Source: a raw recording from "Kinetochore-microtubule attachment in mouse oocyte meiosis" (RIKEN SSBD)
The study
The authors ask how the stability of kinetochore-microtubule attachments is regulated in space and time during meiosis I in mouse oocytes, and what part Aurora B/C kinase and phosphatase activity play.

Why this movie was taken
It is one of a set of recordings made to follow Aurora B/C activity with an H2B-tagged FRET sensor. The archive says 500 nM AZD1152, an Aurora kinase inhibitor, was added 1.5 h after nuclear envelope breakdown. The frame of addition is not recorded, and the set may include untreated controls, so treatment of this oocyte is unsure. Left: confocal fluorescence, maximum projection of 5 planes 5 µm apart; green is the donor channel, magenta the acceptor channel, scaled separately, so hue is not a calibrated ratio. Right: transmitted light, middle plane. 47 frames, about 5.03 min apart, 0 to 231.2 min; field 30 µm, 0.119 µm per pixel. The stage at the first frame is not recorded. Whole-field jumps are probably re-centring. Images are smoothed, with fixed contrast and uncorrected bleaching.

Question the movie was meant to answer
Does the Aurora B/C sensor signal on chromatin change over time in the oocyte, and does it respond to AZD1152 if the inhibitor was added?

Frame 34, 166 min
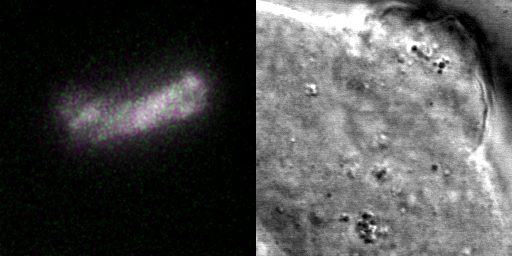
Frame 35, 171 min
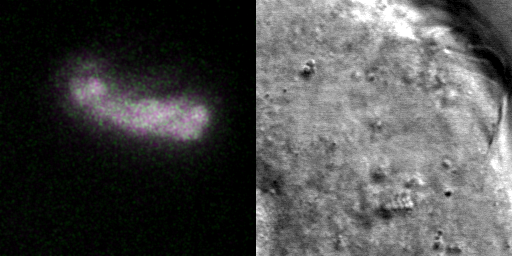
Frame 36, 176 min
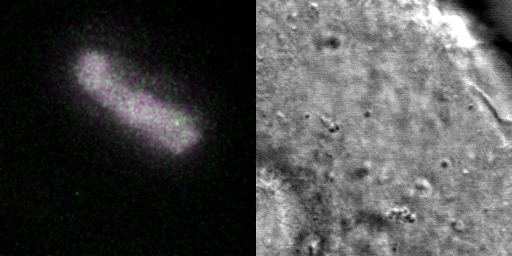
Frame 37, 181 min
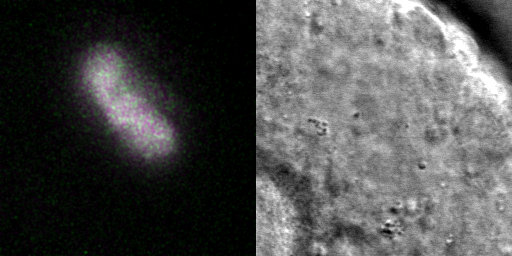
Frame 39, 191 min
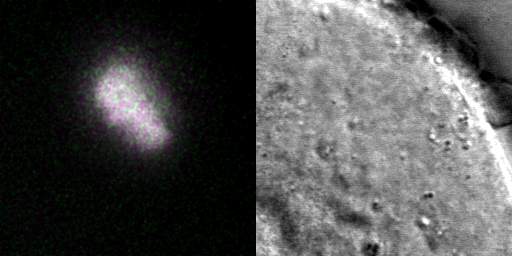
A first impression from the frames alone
Chromatin contracts from a 17-18 µm band to an 8 µm mass after a cortical lobe appears, with no homologue separation. Seen: a pinched cortical lobe lies beside one end of the band at 166 min. The band then shortens steadily to a compact mass by 206 min and stays single. The notes measure area nearly halving while total signal changes by only about 10%. Established: mouse oocytes without Aurora B/C activity can start and then retract polar bodies (PMC3937256, cited in the notes). Inference: the oocyte tried to leave meiosis I, failed to divide, and its undivided chromatin collapsed together. The main rival is a late prometaphase belt contracting into a normal metaphase I plate beside a passing cortical fold.

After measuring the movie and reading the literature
Likely failed polar-body attempt leaves one chromatin clump
A mouse egg cell bulges as if to cast off its first polar body and its chromosomes then draw together into one clump; one of three sister eggs shows the whole failed attempt clearly, but neither the cell-cycle state nor the drug treatment of this egg was recorded.

First, what is missing. Proof that this oocyte (L25) entered anaphase needs securin or cyclin B, spindle and membrane labels. None was recorded, its treatment is unknown, and the source paper could not be opened. Exit from meiosis I is therefore inferred for L25.

In a normal first division the oocyte aligns paired chromosomes, parts them and casts one set off in a polar body. L25 looks as if it tried and failed. Chromosomes still scattered at 136 min gather into a band 16 by 5 µm while a pinched cortical lobe lies near one end. The lobe is clear in three frames, then a fold, then absent from the visible cortex. From 176 to 206 min the band shortens from 16.2 to 7.6 µm.

This survives a threshold-free test: long-axis spread falls by 52%, but the short axis widens by 17%. The change is mostly shortening and rounding. The reported near-halving of area is partly an effect of the adaptive threshold; fixed thresholds give 26-29%. Signal ends 4-7% lower, so loss or bleaching cannot explain it, and a band turned end-on should have lost much more in a maximum projection. Tilt may still contribute. The projection cannot show whether homologues parted. L25's shallow two-hump profile does not help, because L1 gives equal dips without anaphase.

Three sister movies were opened. L20 shows the full event: chromatin stretched toward a bulge, two masses joined by a thread, a large polar body taken back, and a single clump. L15 shows only the beginning before its film ends. L1 shows neither lobe nor clump, and ends as a plate of separate stretched bivalents. Thus the full sequence repeats in 1 of 3 sisters, and a clump follows the lobe in 2 of 2 oocytes filmed beyond it, L25 included. These are four oocytes from one session, and no wider claim is made.

A failed exit from meiosis I is the best reading of L25, about 80%. A normal belt contracting beside an unrelated fold remains the main rival, about 11%; L25 never shows L20's plain two-mass stage. Aurora B/C inhibition as the cause is about 60% and untested: L25 and L20 have flat sensor ratios, and only L15 shows a change.

The phenotype is known. PMC3937256 reports that oocytes with Aurora B and C perturbed start and then retract polar bodies, and likens this to AZD1152 treatment. Reviews and other perturbations agree. The source abstract does not mention it. What remains is a 5 min time course of chromatin shortening in two oocytes, which is of modest interest. Fine z-stacks with spindle, membrane and securin markers in oocytes of known treatment would decide it.

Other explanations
(1) Late prometaphase belt contracting to a metaphase I plate beside an unrelated fold, about 11%. For: belts contract, L1 shortens from about 21 to 14 µm, and L25 has no unequivocal two-mass stage. Against: L1 (one comparator, treatment unknown) ends as stretched separate bivalents with long-axis s.d. 3.94 and short-axis 3.23 µm, not a round clump of 2.33 x 2.18 µm; L20's clump follows a plain polar-body attempt. 
(2) Polar body completed with a chromatin set outside the field, about 4%. Against: signal stays within about 10% and the humps merge. 
(3) Dying oocyte or pyknosis, about 5%. Against: smooth cytoplasm and cortex at the end; not tested with a viability marker. 
(4) Band tipping end-on in a projection. A 16 µm rod on end would span about four planes, and a maximum projection would lose much of its signal; signal changed by -4 to -7%. Tilt is thus unlikely to explain most of the shortening but may add to it. 
(5) For the cause only: injection, light damage or spontaneous failure instead of the inhibitor, about 40% together.

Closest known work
Nearest: PMC3937256 (opened). Mouse oocytes expressing dominant-negative Aurora C, perturbing Aurora B and C, begin to extrude polar bodies, fail cytokinesis and retract them (Movie S4, H2B-mCherry, every 20 min), said to resemble ZM447439 or AZD1152 treatment; result polyploid. Same: species, stage, outcome, drug named. Differs: I found no measurement of chromatin shortening in the passages read. 
PMC4534787 (opened): review; kinase-dead Aurora C gives misalignment, premature segregation and failed meiosis I cytokinesis, partly reproduced by AZD1152. No dynamics. 
PMC8102010 (opened): Aurora A knockout plus reversine, some oocytes retract the polar body. Different cause. 
PMC3878103 (opened): MKlp2 inhibition; cytokinesis starts but does not complete. Different target. 
Left as new: only the 5 min time course of chromatin shortening, in two oocytes.

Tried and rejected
Sensor ratio as a treatment marker: L15 rises from 0.66 to about 1.3 over 45 min, so a change can be detected, but L25, L20 and L1 are flat; untreated, already inhibited and unresponsive sensor cannot be told apart, and channels are display-scaled. 
Area by adaptive threshold (-45%) was replaced by fixed thresholds (-26 to -29%) and second moments. 
Profile dip as a test of separation: reaches 0.9 in L20 but is also 0.05-0.39 in L1 with no anaphase, so L25's 0.14-0.17 is no evidence of separation. 
Turning of the band from about +14 to -53 degrees (frames 34-37) could not be separated from oocyte movement. Volume could not be measured.

